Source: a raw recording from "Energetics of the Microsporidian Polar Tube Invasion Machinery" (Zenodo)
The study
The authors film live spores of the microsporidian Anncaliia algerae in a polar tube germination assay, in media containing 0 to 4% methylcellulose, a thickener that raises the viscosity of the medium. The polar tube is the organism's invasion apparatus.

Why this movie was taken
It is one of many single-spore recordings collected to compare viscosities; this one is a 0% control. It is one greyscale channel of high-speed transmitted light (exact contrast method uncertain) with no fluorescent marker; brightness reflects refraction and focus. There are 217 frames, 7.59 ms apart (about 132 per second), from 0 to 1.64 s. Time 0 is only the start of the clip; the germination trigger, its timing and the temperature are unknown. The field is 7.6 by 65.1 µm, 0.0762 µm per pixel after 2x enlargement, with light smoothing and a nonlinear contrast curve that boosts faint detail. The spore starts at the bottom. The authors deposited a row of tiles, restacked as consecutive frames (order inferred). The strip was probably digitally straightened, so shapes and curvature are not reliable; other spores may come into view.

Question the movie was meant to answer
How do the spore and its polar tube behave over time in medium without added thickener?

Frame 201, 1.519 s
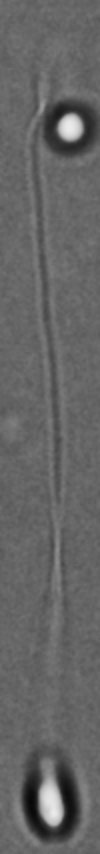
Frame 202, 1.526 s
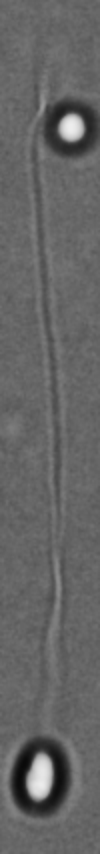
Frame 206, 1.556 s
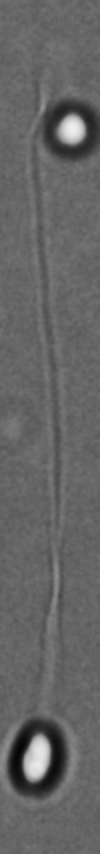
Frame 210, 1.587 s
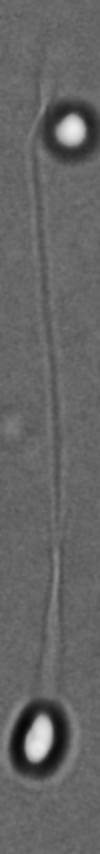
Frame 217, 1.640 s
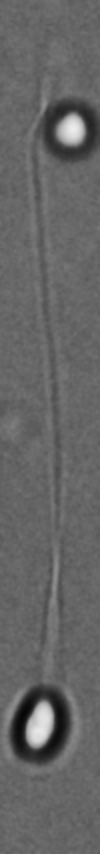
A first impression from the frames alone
The delivered body looks larger than the tube could have stored, so cargo must flow very fast, distend the tube, or swell after exit. Seen: a refractile body appears at 1.442-1.450 s and its core grows from about 1.2 to 1.9 µm by 1.519 s, then to about 2.05 µm. Inference: taken as spheres, these are about 0.9, 3.6 and 4.5 cubic µm. A 0.1-0.2 µm wide tube of about 56 µm reach would hold at most about 1.8 cubic µm. A gain of about 2.7 cubic µm in 70 ms through a 0.2 µm bore needs a mean speed near 1.2 mm/s, several times the fastest tip advance of about 330 µm/s. The tube therefore probably cannot have held all the cargo at its resting width. Either much of it travels from the spore within tens of milliseconds, the wall distends strongly, or the body takes up water after exit. The apparent core size depends on refraction, so the volumes are rough.

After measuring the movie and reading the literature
Invasion tube empties toward its tip during delivery
In three of four movies in which this parasite delivered its cell contents, the invasion tube lost its full look from the spore end toward the tip at roughly 1 mm per second after a droplet had begun to grow, which fits fast flow through the tube but does not rule out a narrowing tube wall or a swelling droplet.

First, what is missing: flow was not measured directly. That needs a cargo label, calibrated droplet volume and true tube width, none of which these movies carry.

The invasion tube of Anncaliia algerae is about 100 nm wide, yet a droplet micrometres across appears at its tip. The reader asked whether the tube could have stored it. The droplet and its growth are real: its bright core widens from 1.35 µm at frame 192 to 1.95 by about frame 200 and 2.14 by frame 210. The volumes are soft, because one frame gives 1.4 to 2.1 µm depending on threshold. A general focus sweep is unlikely, since a static spot and the spore core stay steady.

The tube offers a check. In 4 of 4 delivering movies the droplet begins to grow while the tube still looks full, and the tube then fades. In 3 of those 4, all without thickener, fading runs from spore to tip: about 1.4, 0.7 and 0.7-0.9 mm/s. The 4% movie shows no such order. The order fails at one contrast level in two of the three movies, and in the main movie lasts under three frames. Neither of two tubes without a droplet collapses.

I favour cargo streaming from the spore through a widened tube, the fading being the tail of the cargo. A wave of wall narrowing or straightening would look alike. Growth rate over front speed gives a bore near 0.2 µm in two movies, like filled tubes in another species, but it rests on uncalibrated volumes.

Several results count against flow as the whole story. Only 63% of the final apparent volume is present at frame 197 here, and about 25% when the front starts in spore 3. In spore 8 most apparent growth follows the front, and its final apparent volume, about 12 µm³, exceeds a dormant spore's 8.8 µm³. Swelling, rounding, dilute trailing fluid or optical enlargement must therefore contribute later.

So the observation holds, and the storage argument is partly supported: fast flow with widening is favoured early, swelling or optics late. The idea is not new in kind. The size mismatch is stated for this species; the source paper proposes late expulsion by spore buckling, with about 3.3 µm³ of spore volume lost; wider filled tubes and swelling sporoplasms are published. What I did not find in print is the label-free emptying order and its speed, and the 1992 study of sporoplasm expulsion could not be read.

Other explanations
1. Tube distension (goes with flow): ~75% that it contributes. For: shaft looks thick before and thin after; filled tubes are wider in other species. Against: optical width is not physical width.
2. Swelling or rounding after exit: ~55% that it contributes after the front, ~15% as the main cause before it. For: growth after the shaft has emptied in the main movie, spore 3 and spore 8; the >8.8 µm³ apparent size in spore 8; Nosema sporoplasms grow from 1.96 to 2.97 µm over about 10 min. Against: published swelling takes minutes; dilute trailing fluid or defocus could do the same.
3. Focus or refraction only: ~15-20% as the main cause of the apparent growth. For: threshold dependence; body bright, dark or ringed in different movies. Against: steady spot and spore core during growth; shaft emptying.
4. Stored load merely released: ~15%. For: once the front has passed, the moving plug may be stored material. Against: growth begins with the shaft still full.
5. Front is a wave of wall narrowing or straightening, not a cargo edge: ~30%. The tube visibly straightens at emptying in spore 8 and 4% spore 7. Not separable here.

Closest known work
Nearest: PMC7526891 (opened), same species: states the puzzle of a 2-3 µm sporoplasm through a 100 nm tube; reports cargo emergence, reduced tube waviness as cargo emerges, nuclei at 270 ± 115 µm/s, at 14-50 frames per second. Left as new: the label-free spore-to-tip emptying order and its approximate speed, in 3 events.
PMC10942582 (opened): source paper; late expulsion by buckling or bubbles, from sectioned spores and nuclear tracks. No droplet growth curve or emptying front in passages read.
PMC10865828 (opened): N. bombycis tubes 80-110 nm without and 120-205 nm with vesicles; sporoplasm 1.96 to 2.97 µm in about 10 min. Static images.
PMC10931468 (opened): V. necatrix filled tubes nearly double in internal diameter. Cryo-ET snapshots.
PMC10381864 (opened): review, tube diameter can rise from 100 to 600 nm.
PMC7021473 (opened): N. bombycis sporoplasm 2.7-5.2 µm after extrusion.
Frixione et al. 1992, on sporoplasm expulsion dynamics, was not available and may already describe this.

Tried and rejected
Radial-profile body radius: script failed after one frame twice, so only threshold areas are used. Spore shrinkage as a volume check: outline falls only ~3% over 190-200 and core size is dominated by optics; no buckling volume readable. Front in the 4% movie: half-loss not ordered, with crossing tubes and clutter. Front unusable at 35% (main) and 65% (spore 8); coarser fit at 25% in the main movie had the opposite sign because top bands dim early, at 191-193, probably as the tip moves (inference).
Processing: frame order and straightening are inferred, and smoothing and the asinh curve distort contrast and volume, so they can bias sizes and half-times. They are unlikely to create the order alone: spore 8 is an unstraightened crop and shows it at two levels. Display-curve inversion was not attempted because its parameters are unknown.

